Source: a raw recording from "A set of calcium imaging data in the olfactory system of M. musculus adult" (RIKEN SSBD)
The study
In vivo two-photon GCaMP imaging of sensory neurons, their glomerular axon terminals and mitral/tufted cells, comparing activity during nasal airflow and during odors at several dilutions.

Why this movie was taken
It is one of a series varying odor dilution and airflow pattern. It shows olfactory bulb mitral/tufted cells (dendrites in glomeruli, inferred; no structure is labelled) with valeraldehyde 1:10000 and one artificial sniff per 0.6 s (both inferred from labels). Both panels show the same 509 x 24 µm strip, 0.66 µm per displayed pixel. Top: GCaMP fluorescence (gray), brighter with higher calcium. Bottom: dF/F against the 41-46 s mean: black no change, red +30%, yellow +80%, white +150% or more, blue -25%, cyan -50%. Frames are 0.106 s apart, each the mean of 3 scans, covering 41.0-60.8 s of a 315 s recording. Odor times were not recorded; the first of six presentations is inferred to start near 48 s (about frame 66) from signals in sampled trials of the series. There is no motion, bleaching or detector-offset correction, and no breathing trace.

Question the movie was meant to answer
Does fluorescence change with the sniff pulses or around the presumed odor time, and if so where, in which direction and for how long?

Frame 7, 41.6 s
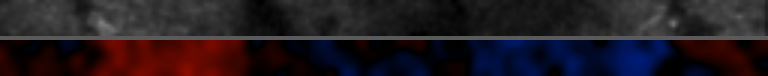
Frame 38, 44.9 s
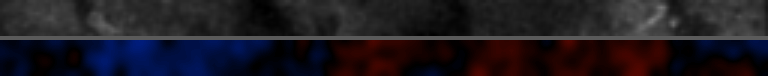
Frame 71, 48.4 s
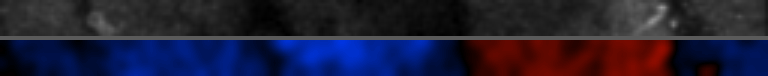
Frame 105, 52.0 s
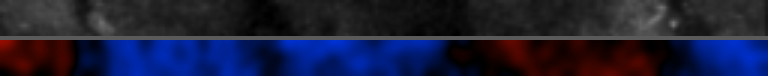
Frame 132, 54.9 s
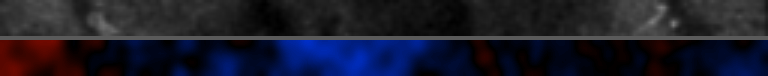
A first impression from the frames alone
Suppression ends when the outer module stops peaking, although the adjacent far-side neighbour is still strongly active. The kymograph through the 110 µm territory shows two missing peaks (expected near 49.2 and 49.8 s), then a switch from deep trough to above-mean within about one or two frames near 50.4 s. At 50.5 s this territory is already positive, while the adjacent far-side neighbour is still near +80% or more and the outer module has fallen further. The notes give the far-side neighbour a clear third peak at 50.3-50.4 s that the outer module lacks. So the suppression matches the outer module's two-peak response better than the nearer module's three-peak one. Inference: the effective inhibitory source may be the more distant outer module or an unseen glomerulus, or the inhibition may fatigue or need a threshold level of drive. Light scattered from the excited pair would raise this territory's signal, so it cannot produce the dip but could add to the early recovery.

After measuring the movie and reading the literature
Silenced patch recovers while its neighbor still responds
In one odor presentation in a mouse smell centre, one patch stopped following the air pulses for two sniffs while two others responded strongly, then followed the third sniff fully even though its nearest neighbor was still responding at about half strength.

One event was available, and the test that would name the inhibitory source, a comparison over several presentations, could not be run.

The movie shows mitral/tufted signals in a strip of olfactory bulb driven by air pulses 0.6 s apart. A territory about 110 µm wide follows every pulse outside the odor window: its rise is 0.74±0.07 on the gray-panel scale over 29 control sniffs, never below 0.63. When odor arrives, two modules on its left brighten strongly and the territory loses two beats (rises 0.16 and 0.24). At the third sniff it rises 0.88, on schedule, in the same frame in which its neighbor brightens again, while the outer module only decays. None of 14 non-overlapping control windows is as weak as the two lost beats. The separate dF/F panel gives the same pattern, with percentages 2.6-fold smaller for the territory. The observation is correct; scatter, clipping, motion and detector undershoot do not produce it.

The cause is untested. 'Still strongly active' partly reflects slow calcium decay. After an assumed decay correction, the neighbor's third drive is 39-51% of its first and the outer module's 6-11%. Both have fallen, so a threshold on the neighbor or on summed drive fits one event as well as a special outer source. Nor is the loss confined to this territory. Two of two other independent territories also have pulse-locked amplitudes below all 14 control windows during the same sniffs, and normal ones afterwards. This suggests a shared cause tied to odor strength, either broad inhibition or a direct effect on airflow-sensitive sensory neurons.

Some measurements weaken that reading. R3 is barely below its control minimum and irregular. Single affected sniffs of R1 and R3 fall within control range, and R1/R2 recover by 50.25 s. In the continuous recording R1 and R3 do not dip significantly. In 26 airflow-only sniffs the territory tracks neither module, though drives there are small.

The continuous recording has no third transient in either module, so it cannot test the claim; its small dip argues against electronic undershoot.

The nearest opened paper shows mitral/tufted suppression by earlier-activated glomeruli through a broad network (PMC12236928). Others describe inhibition from a few glomeruli regardless of distance (PMC6367436) and suppression that grows with excitation (PMC11908152). What is left as new is the sniff-by-sniff release beside a still-responding neighbor, seen once. The likely source paper could not be opened.

Deciding needs the five remaining presentations and other dilutions, with decay-corrected drive of both modules, and sensory-terminal imaging.

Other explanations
A) The outer module is the selective source and the near module contributes little (the reader's lead reading): about 15%. For: outer drive falls to 6-11% while near falls only to 39-51% as T recovers. Against: R1/R2 and R3 lose and regain modulation over the same sniffs. One coincidence cannot separate the sources.
B) Odor acts on T's sensory neurons (receptor inhibition or antagonism of airflow responses) and washes out by sniff 3: about 18%. For: loss starts with the first odor sniff and needs no bulbar source. Against: it would have to act in several territories. No sensory neurons are imaged here.
C) An unseen glomerulus outside the 24 µm strip: about 12%. Cannot be excluded.
D) Fatigue of inhibition or a fixed delay: about 5%. Needs other presentations.
E) Timing within the sniff, inhibition working only if the near response leads T's: about 2%. Interpolated half-rises lead T's by about 79, 56 and 15 ms in sniffs 1-3, the right direction, but the third is within one 106 ms frame and is not resolved.
F) Artefact: about 3%. Light spread has the wrong sign. Detector undershoot should follow brightness, yet equally large responses in the continuous movie give a T dip of 0.007 raw units against 0.031 here. Motion and clipping are small.
Processing: averaging 3 scans and smoothing blur timing and edges but cannot remove two beats and spare the third. The display black level inflates gray-panel percentages 2.6-fold for T, not the pattern, which the separate dF/F panel repeats. Excerpting one of six presentations may make a chance coincidence look like a rule.

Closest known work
Nearest opened: PMC12236928 (passages). Mitral/tufted cells of later-activated glomeruli are suppressed by earlier-activated ones, via a broad network, for more than 180 ms. Same: suppression of output while other glomeruli are odor-driven. Left as new: release on a later sniff while the adjacent module is still responding, seen once.
PMC6367436 (opened): strong lateral inhibition from a few randomly placed glomeruli, constant with distance up to 1 mm; weak inhibition from many is commoner. So the nearest module need not be the source. Differs: spot stimulation and spikes.
PMC4801895 (opened): inhibitory maps over more than five glomerular diameters, non-symmetrical and distance-dependent, effects under 50 ms. Differs as above.
PMC11908152 (opened): mitral/tufted glomerular imaging in which more excitation drives more suppression in subsets of glomeruli. Close to the graded explanation; across concentrations, not sniffs.
PMC6597857 (opened): inhalation-linked suppression seen with GCaMP6f in mitral/tufted cells; no source matching.
PMC13116878 (opened): airflow-dependent basal glomerular activity; mentions odor-inhibited glomeruli.
PMC7335155 (search summary only): widespread antagonism in sensory neurons with odor mixtures; relevant to rival B.
Economo et al. 2016 (Neuron), on selective inhibition among glomeruli, is in the reference list of PMC13116878; not opened.

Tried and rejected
Light spread, bright and dark clipping, duplicated frames and motion, detector undershoot (continuous movie as control): none explains the missed peaks. Residual calcium alone as the near module's third response: rejected, since the signal rises by 0.8 in one frame and the rise survives decay correction. The near module's own airflow rhythm: rejected, baseline drive 0.13-0.16 against 1.1-1.5. Latency change in the near module: not resolved at 0.106 s per frame. Continuous movie as a test of source: uninformative. Airflow-only sniffs as a test of source: no coupling to either module in 26 sniffs, underpowered. Withdrawn from my first draft: that the near module exceeded the reader's '+80% or more'; that compared the black-subtracted gray scale with the movie's dF/F scale.

